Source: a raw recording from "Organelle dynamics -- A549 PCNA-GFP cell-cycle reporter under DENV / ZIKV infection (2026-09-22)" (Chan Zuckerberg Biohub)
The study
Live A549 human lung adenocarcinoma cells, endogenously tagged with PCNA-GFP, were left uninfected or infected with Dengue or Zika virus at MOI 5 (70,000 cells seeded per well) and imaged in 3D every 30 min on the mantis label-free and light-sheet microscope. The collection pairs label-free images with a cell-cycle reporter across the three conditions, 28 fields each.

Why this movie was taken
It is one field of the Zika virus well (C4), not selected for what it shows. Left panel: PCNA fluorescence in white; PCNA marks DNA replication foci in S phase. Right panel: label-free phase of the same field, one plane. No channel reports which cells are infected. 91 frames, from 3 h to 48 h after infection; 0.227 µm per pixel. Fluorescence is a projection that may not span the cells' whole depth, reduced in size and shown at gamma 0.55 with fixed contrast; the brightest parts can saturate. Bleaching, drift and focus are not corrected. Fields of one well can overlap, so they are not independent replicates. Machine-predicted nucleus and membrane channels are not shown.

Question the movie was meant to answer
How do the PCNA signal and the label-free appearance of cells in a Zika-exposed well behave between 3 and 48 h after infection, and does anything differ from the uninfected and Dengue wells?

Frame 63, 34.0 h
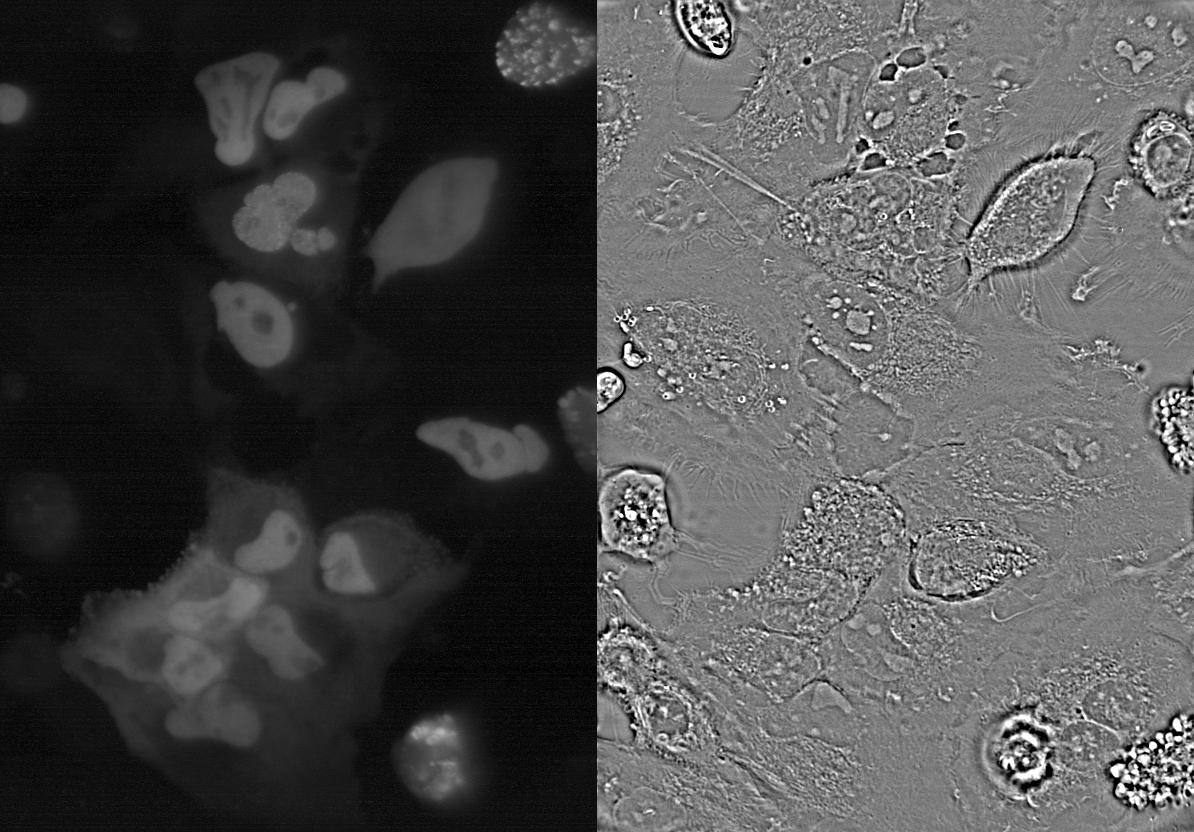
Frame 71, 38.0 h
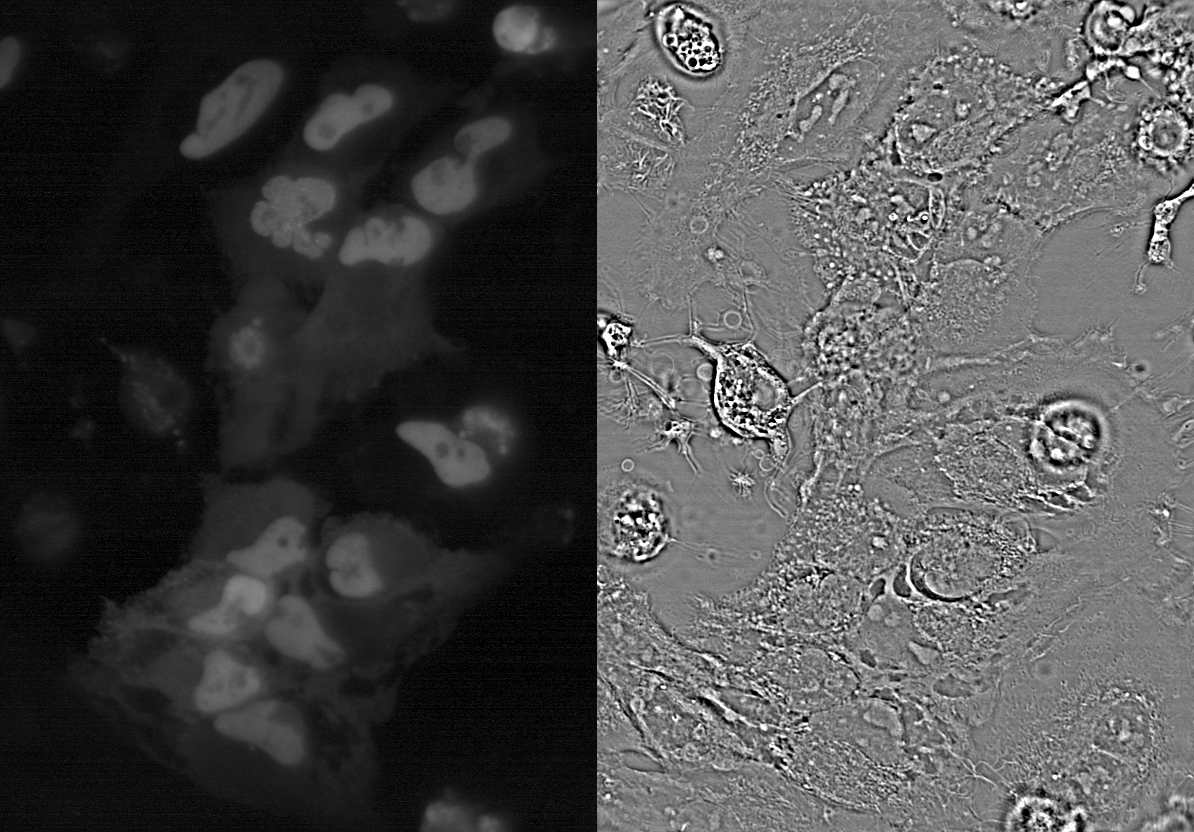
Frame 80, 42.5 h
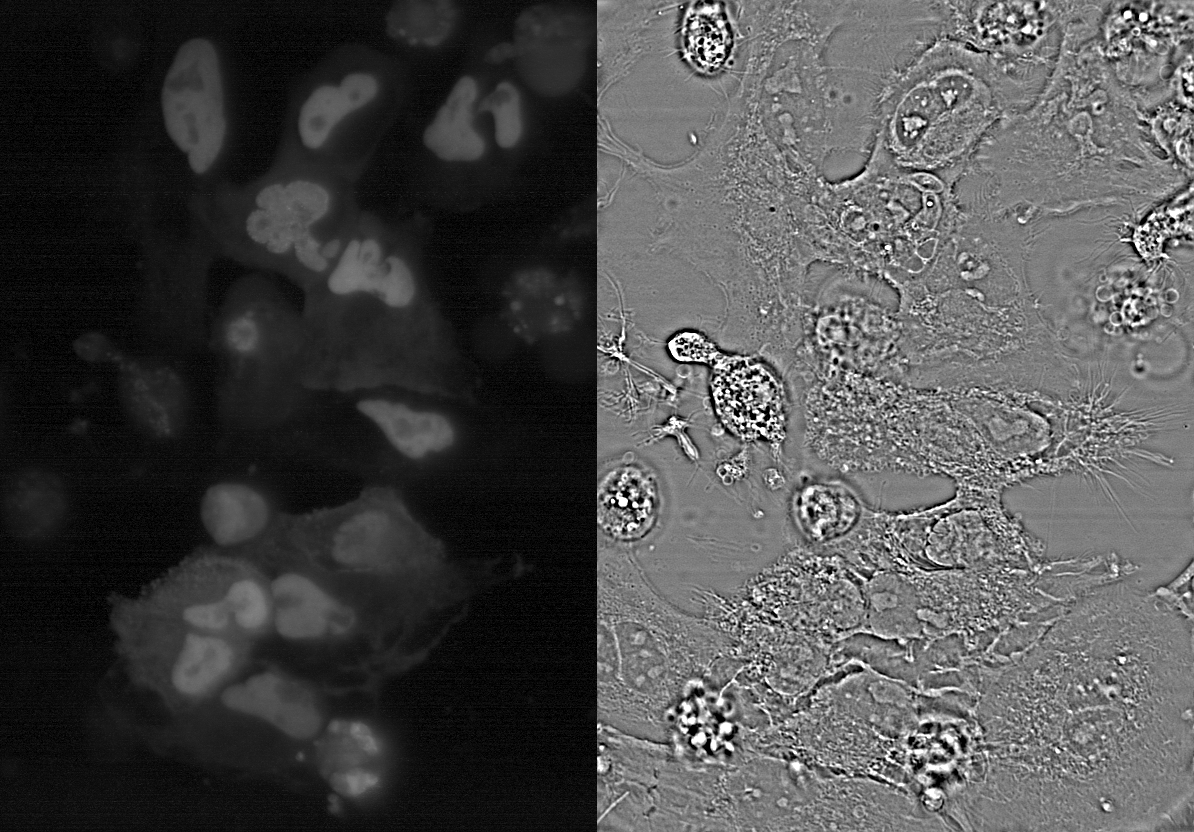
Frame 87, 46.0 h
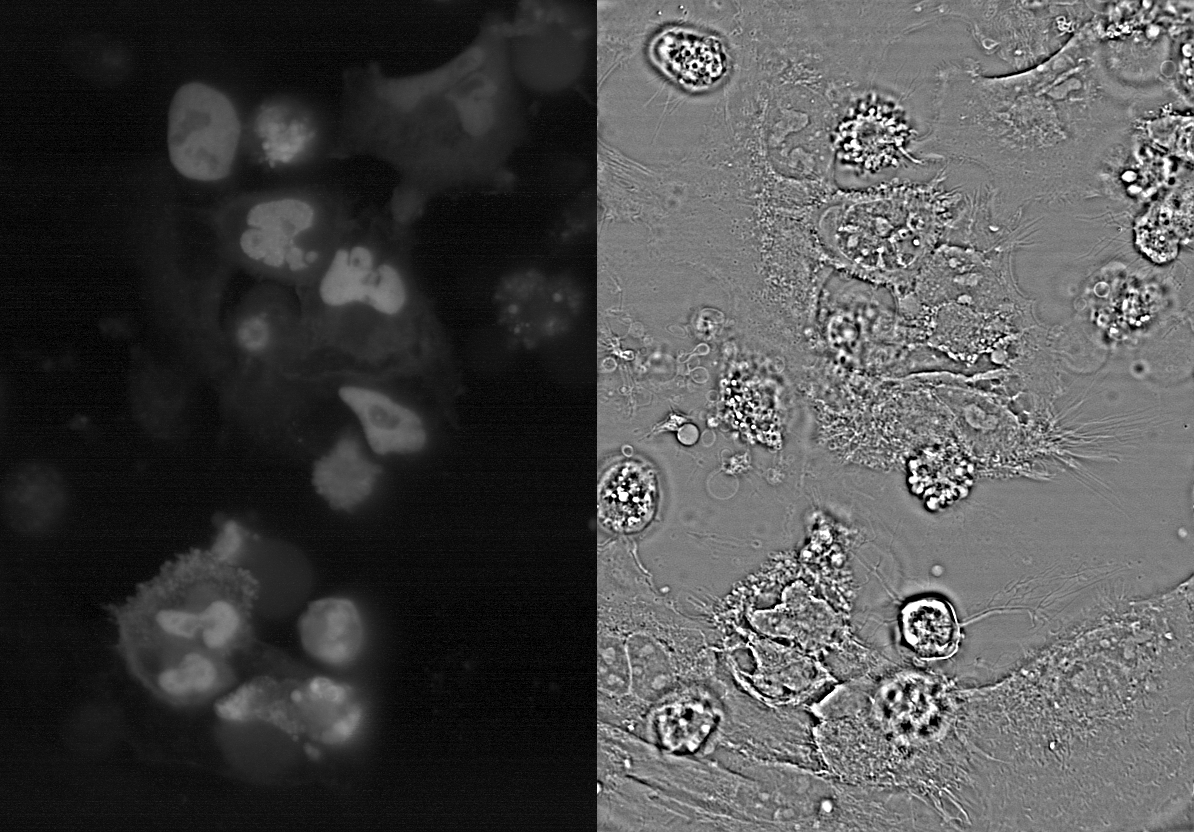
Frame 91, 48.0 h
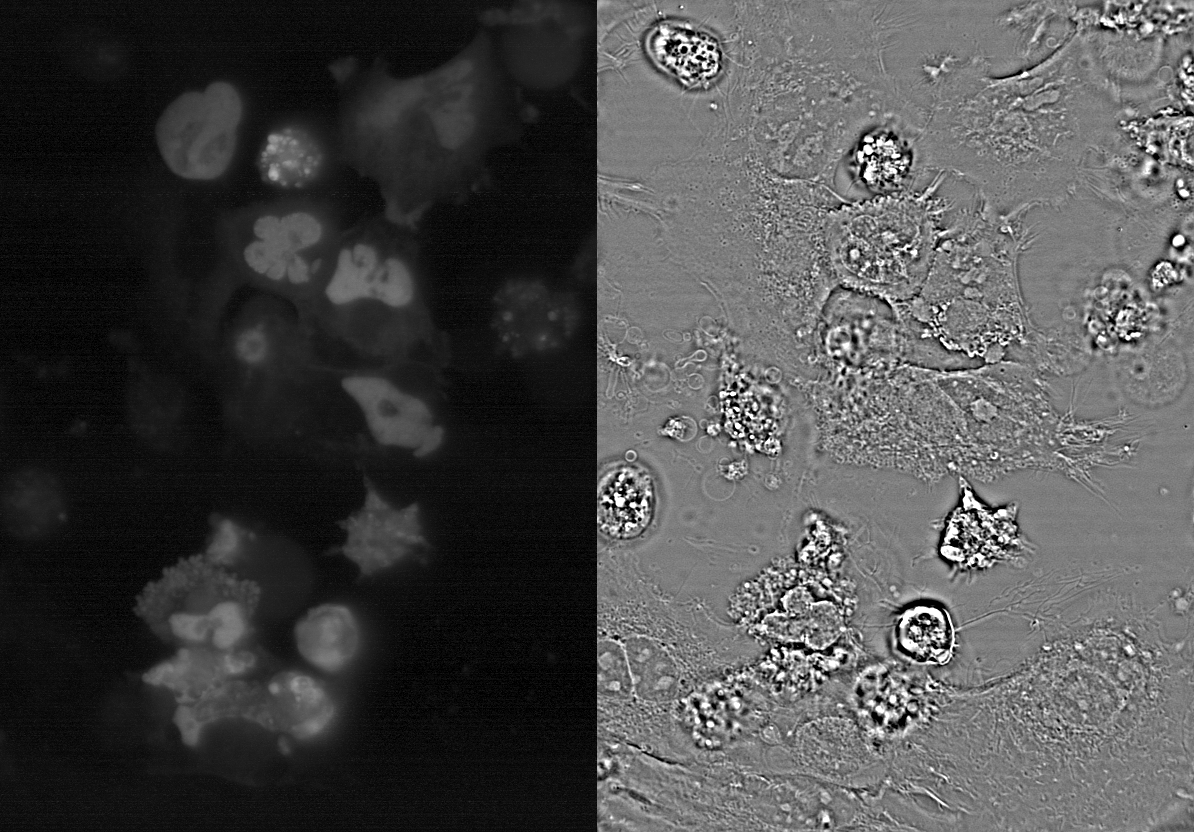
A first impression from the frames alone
A deformed nucleus releases PCNA and does not visibly recover it. Seen: the bent dumbbell holds PCNA through 42.5 h. By 44 h PCNA fills a still-flat cell, which stays flat with no strong nuclear PCNA to 48 h. Known: many ruptured interphase nuclei reseal and re-import proteins within minutes to a few hours. Inference: lasting loss suggests failed resealing, failed import or a large tear. Mitotic entry without rounding is less likely. Persistence across nine half-hour intervals makes this more than a brief leak.

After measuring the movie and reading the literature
Lobed nucleus leaks PCNA, then partly refills
In a Zika-exposed dish, one cell's two-lobed nucleus suddenly lost the protein PCNA into the rest of the cell, one lobe before the other, and over the next four hours the first lobe regained only part of it.

One cell in one of six movies shows this, and no marker of envelope, chromatin or infection was filmed, so rupture is inferred and a viral cause is untested.

The cell is a daughter of a division at about 34 h. Its nucleus reformed irregular, drew into two lobes joined by a thin neck, and at 43.5 h held PCNA at about 13 times cytoplasm. By 44.0 h the left lobe had emptied, 139 to 39 on a linearised scale, while cytoplasm rose from 11 to 31. The cell stayed flat and a nucleolus-like body persisted in phase. The sister nucleus did not dim, so bleaching and focus are poor explanations of the leak.

Two features change the first reader's account. First, the loss is not simultaneous: at 44.0 h the right lobe still holds 133, reaching about 79 by 45 h. That argues for a local tear and against mitosis or regulated export. Whether a slow neck or true separation protected the right lobe is not resolved.

Second, 'does not visibly recover' is too strong. The left lobe climbs from 39 to 82, and from 0.16 to 0.41 of its sister's brightness, against 0.56 before. But the ratio to cytoplasm rises mainly in the first 2 h and shows no trend over the last five frames; the right lobe shows no recovery in ratio; cytoplasm also brightens by about a quarter; and the sister dims at the end, inflating the last values. Projection and changing thickness could therefore account for part of the refill. Partial, early recovery of one lobe is the claim that remains.

After its own mitosis the same cell went from a ratio of 2.2 to 8.6 in 2 h and cleared its cytoplasm. After the leak it stayed near 2-2.8 at 4 h. Continued leakage, repeat rupture, incomplete sealing or weak import could each cause this.

A detector that recovers this event found no second clear case in two other Zika, two uninfected and one Dengue field. That is too few to compare wells.

The record has no paper. The nearest known work, PMC4962089, describes spontaneous ruptures with a slow-recovering group and discusses the same causes. Rupture-prone blebs form within 12 h of mitosis (PMC13761373). Zika protease degrades nucleoporins (PMC7354628), a possible but untested link. What is left is one well-resolved example of lobe-by-lobe loss. An import reporter, BAF or cGAS, a chromatin marker and viral antigen, imaged every few minutes and counted in all fields, would decide it.

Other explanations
1. Mitotic entry without rounding: about 4%. Against: lobe-by-lobe loss, a persistent nucleolus-like body, no plate or daughters in the 4 h to movie end.
2. Early cell death with general permeability: about 8%. For: many cells die in this well, and boxed signal falls 17% at the leak. Against: the cell stays spread, boxed total then stays 743-812 over frames 83-90, and PCNA is held above cytoplasm. Later death is unseen because the movie ends.
3. Focus, bleaching, projection or overlap: about 3% for the leak. Sister nucleus is stable at the event. For the size of the refill, projection and cell thickness are a serious partial rival, since cytoplasm/sister rises by about a quarter.
4. Regulated export or failed import without a tear: about 5%. Against: over 70% lost in one lobe within 30 min while the other keeps most.
5. Right lobe draining into the left: plausible for frames 83-85. From 85 to 89 both lobes rise or hold, so it does not explain the later part.
6. Zika effect versus ordinary fragility of lobed A549 nuclei: cannot tell from one cell without an infection marker.

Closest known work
Nearest: PMC4962089 (opened, passages). Spontaneous ruptures in LMNA-knockout fibroblasts; recovery half-time 54 +/- 44 min, with fast (13 min) and slow (67 min) groups among events that recovered fully; poor resealing, simultaneous leakage and repeat rupture discussed. Same: sudden loss, slow refill, same candidate causes. Differs: NLS reporter, lamin-null cells, no virus. Left as new: only a single example with lobe-by-lobe loss and a low plateau at 4 h, in a Zika-exposed well.
PMC13761373 (opened, passages): blebs typically form within 12 h of mitosis and rupture; repair cited as about 10 min. Same: rupture of a misshapen nucleus, here about 10 h after mitosis. Differs: blebs, no virus.
PMC7354628 (opened, passages): Zika and Dengue NS2B3 degrades nucleoporins; cites kidney-shaped nuclei in Zika infection. Same: a possible reason for weak import. Differs: Huh7; passages read show no live rupture.
PMC8928808 (abstract only): curvature dilutes lamin-B and favours rupture.
PMC5527285 (abstract only): actomyosin, nuclear fragmentation and rupture.
PMC7529418 (abstract only): spontaneous ruptures with lamin deficiency.

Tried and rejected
- First detector (fixed window) missed the target because the right lobe stayed bright; its output is not used.
- Second detector finds the target and supplies the counts.
- The frame-difference figure in a check is wrong (integer wrap-around) and is not used.
- The second reference region in a check mixes moving cells and is not used as a control.
- Left-centre cell, frames 68-71: condenses to a bright ring, so dying rather than comparable.
- Zika field 0031 diffuse cells: diffuse PCNA follows mitosis; not counted.
- Zika field 0103 two-lobed nucleus: severe stretching without a leak through frame 90, unresolved at 91.
- My earlier wording that complete failure of sealing and import is excluded was too strong and is withdrawn.

